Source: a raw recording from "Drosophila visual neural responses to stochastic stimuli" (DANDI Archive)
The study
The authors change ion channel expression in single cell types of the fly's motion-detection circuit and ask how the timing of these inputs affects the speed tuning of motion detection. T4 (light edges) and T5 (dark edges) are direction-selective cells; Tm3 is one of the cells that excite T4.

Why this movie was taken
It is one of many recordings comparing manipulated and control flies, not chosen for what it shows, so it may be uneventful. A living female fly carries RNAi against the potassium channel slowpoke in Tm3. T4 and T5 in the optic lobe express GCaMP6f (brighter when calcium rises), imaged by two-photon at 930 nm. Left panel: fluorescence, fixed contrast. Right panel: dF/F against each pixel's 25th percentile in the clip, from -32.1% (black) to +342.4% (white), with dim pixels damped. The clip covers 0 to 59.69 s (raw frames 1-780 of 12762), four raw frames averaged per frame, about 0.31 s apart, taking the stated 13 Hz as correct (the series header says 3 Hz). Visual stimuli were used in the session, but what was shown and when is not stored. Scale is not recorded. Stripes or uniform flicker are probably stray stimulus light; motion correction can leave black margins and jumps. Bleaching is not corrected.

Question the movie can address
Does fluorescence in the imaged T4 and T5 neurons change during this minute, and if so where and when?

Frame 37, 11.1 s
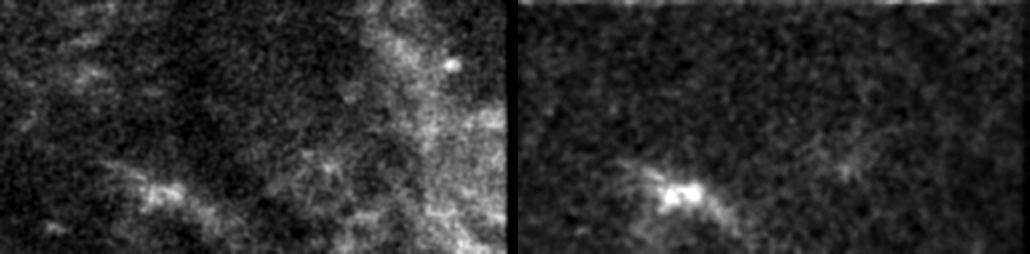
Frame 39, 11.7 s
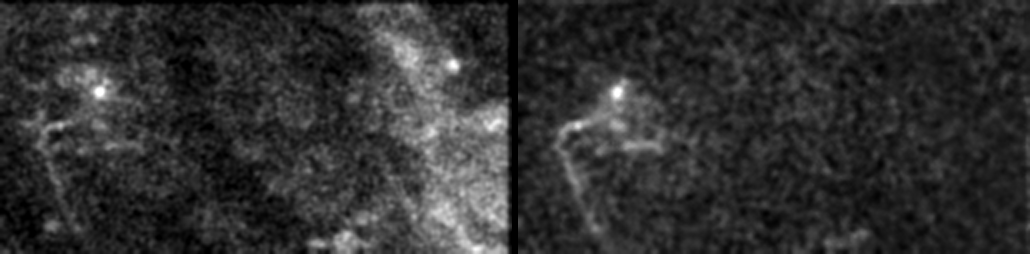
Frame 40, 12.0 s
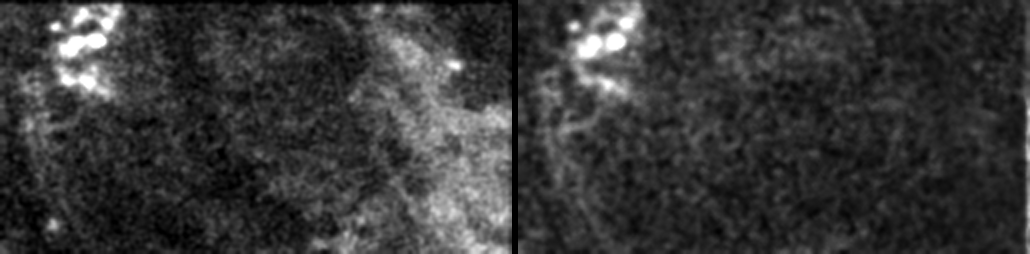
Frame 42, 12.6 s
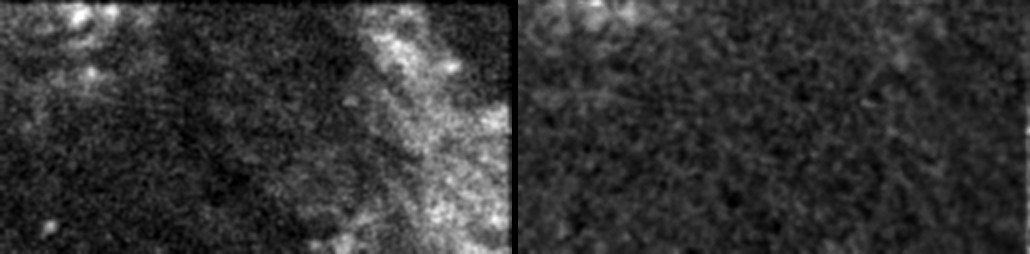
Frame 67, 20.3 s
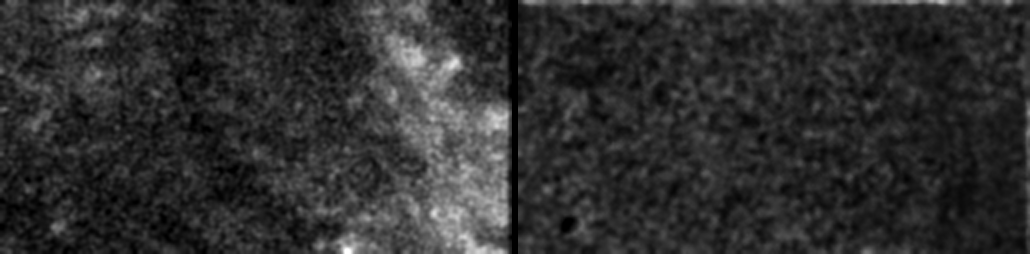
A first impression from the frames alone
Sweep direction, not light polarity, chooses which of two adjacent strips responds. Seen: near the upper field edge, wave 1 lights swellings far from the gap (12.0 s), while waves 3 and 4 light profiles hugging the gap (33.8 to 34.2 s and 45.8 to 46.8 s). Waves 1, 2 and 5 run one way and waves 3 and 4 the other, and each direction includes light-rising and light-falling cases. Established: T4 and T5 with the same preferred direction share a lobula plate layer, and neighbouring layers can prefer opposite directions. Inference: the plane cuts two opposed layers, so direction selectivity can be read within one minute without a stimulus file. Layer identity remains a guess.

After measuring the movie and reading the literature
Opposite motion directions light adjacent fly brain layers
In the motion-detecting neurons of six flies, activity sweeping one way tended to light one strip of tissue and activity sweeping the other way the strip beside it, for both brightening and darkening screens, most clearly in three flies; this matches the known layered map of motion direction.

Two tests that would settle layer identity, edges in known directions and a layer marker, could not be run. One result goes against the reading: in the genetic control, strip maps correlate more by polarity (0.30) than by direction (0.22).

The biology is well known. T4 and T5 axons sort into lobula plate layers by preferred direction, T4 reporting light edges and T5 dark edges. The question was whether one uncurated minute shows this without a stimulus file.

Five waves of calcium cross the left strip, three climbing and two descending. Background light rises at waves 1, 3 and 5 and falls at 2 and 4, which separates direction from polarity. After removal of the background, climbing waves lie away from the dark gap and descending waves mostly against it. Same-direction maps correlate at 0.52, same-polarity maps at 0.20 and maps sharing neither at 0.17. Preferences learned from light-rising waves hold in light-falling waves in 81% of pixels, and the held-out fifth wave falls on climbing-preferring pixels in 97% of its area. The index changes sign in all 15 bands along the gap. Wave 4 is the weakest case: near the top edge it lies as far from the gap as wave 1.

Across six movies, after registration, descending waves lie nearer the gap in 46 of 47 bands for light-rising and 40 of 47 for light-falling waves, and direction outweighs polarity in 5 of 6. Two other flies are clear and three weaker. Over the whole field, mixing compartments, it outweighs polarity in only 3 of 6. The Tm3 RNAi is not needed, as the ordering appears without it.

The first reader's observation is confirmed and the inference supported, with one correction. Right of the gap, in this movie, spots follow polarity (0.58) more than direction (0.23), so the title is true of the strip, not the field.

Averaging four raw frames, excerpting one minute and clipping the display could not make opposite sweeps occupy different depths: drift is at most 0.4 px, and removing saturated pixels leaves the result. Axial motion is untested.

Seen: a two-strip map of responses to opposite sweeps. Untested: that the strips are lobula plate layers, which pair they are, and the mechanism.

The source paper could not be opened, and the record has no layer map. The nearest paper opened, PMC7069908, describes a different direction in each layer with opposite directions adjacent; PMC5047565, PMC5582866 and PMC13211874 agree. Nothing biological is left as new. The value is practical: these recordings can be labelled by direction and polarity without their stimulus logs.

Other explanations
1. Polarity (T4 versus T5) sets the strip: against it, same-polarity correlation 0.20 is near the neither value 0.17 in the main strip, and cross-polarity agreement is 0.84-1.00 in six movies. For it, the control alone has polarity above direction. It holds right of the gap in the main movie. Probability 0.02 for the strip.
2. Motion, focus, display or averaging artefact: drift at most 0.4 px; registration and removal of saturated pixels leave the result; sham windows are flat. Four-frame averaging blurs timing, and an excerpt limits repeats, but neither can place opposite sweeps at different depths. Stored motion correction and axial motion cannot be tested here. Probability 0.02.
3. Different visual positions stimulated: both directions visit most of the strip and the difference is in depth; the stimulus file is absent. Probability 0.03.
4. Slowpoke RNAi in Tm3: similar ordering in the control and in two Mi1 slowpoke flies, though the control is weak. Probability 0.01.

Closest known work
Nearest: PMC7069908 (opened, passages), a review describing Maisak et al. 2013: T4/T5 calcium imaging gives a different direction in each lobula plate layer, opposite directions lie in adjacent layers, T4 is ON and T5 OFF. Same: the essential result. Differs: known stimuli, four directions. Nothing biological is left as new.
PMC5047565 (opened, passages): live maps of T4/T5 terminals in sublayers for four directions. Differs: gratings, no separation by polarity.
PMC5582866 (opened, passages): lists layers 1 to 4 with preferred directions and tests all T4 and T5 subtypes with ON and OFF stimuli.
PMC13211874 (opened, passages): ON and OFF edges in four directions used to pick T4/T5 terminals automatically. Differs: known stimulus.

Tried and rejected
Polarity as organiser of the strip: rejected in the main movie, but the control shows polarity above direction. Polarity right of the gap: holds in the main movie (0.58), not tested in the others. Whole-field correlations mix compartments: direction outweighs polarity in only 3 of 6 movies there (main 0.39/0.33, rec_15982504 0.47/0.24, rec_15982841 0.43/0.22; the reverse in 15983335, 15982907 and 15982787). Whole-field cross-polarity agreement is 67-96%. Depth-shift null: observed r 0.68; shifted maps reach 0.56 at most, mean -0.17, so the margin over the best shift is modest, as smooth maps would give. Registration and removal of saturated pixels did not change the result. Layer numbers could not be assigned.

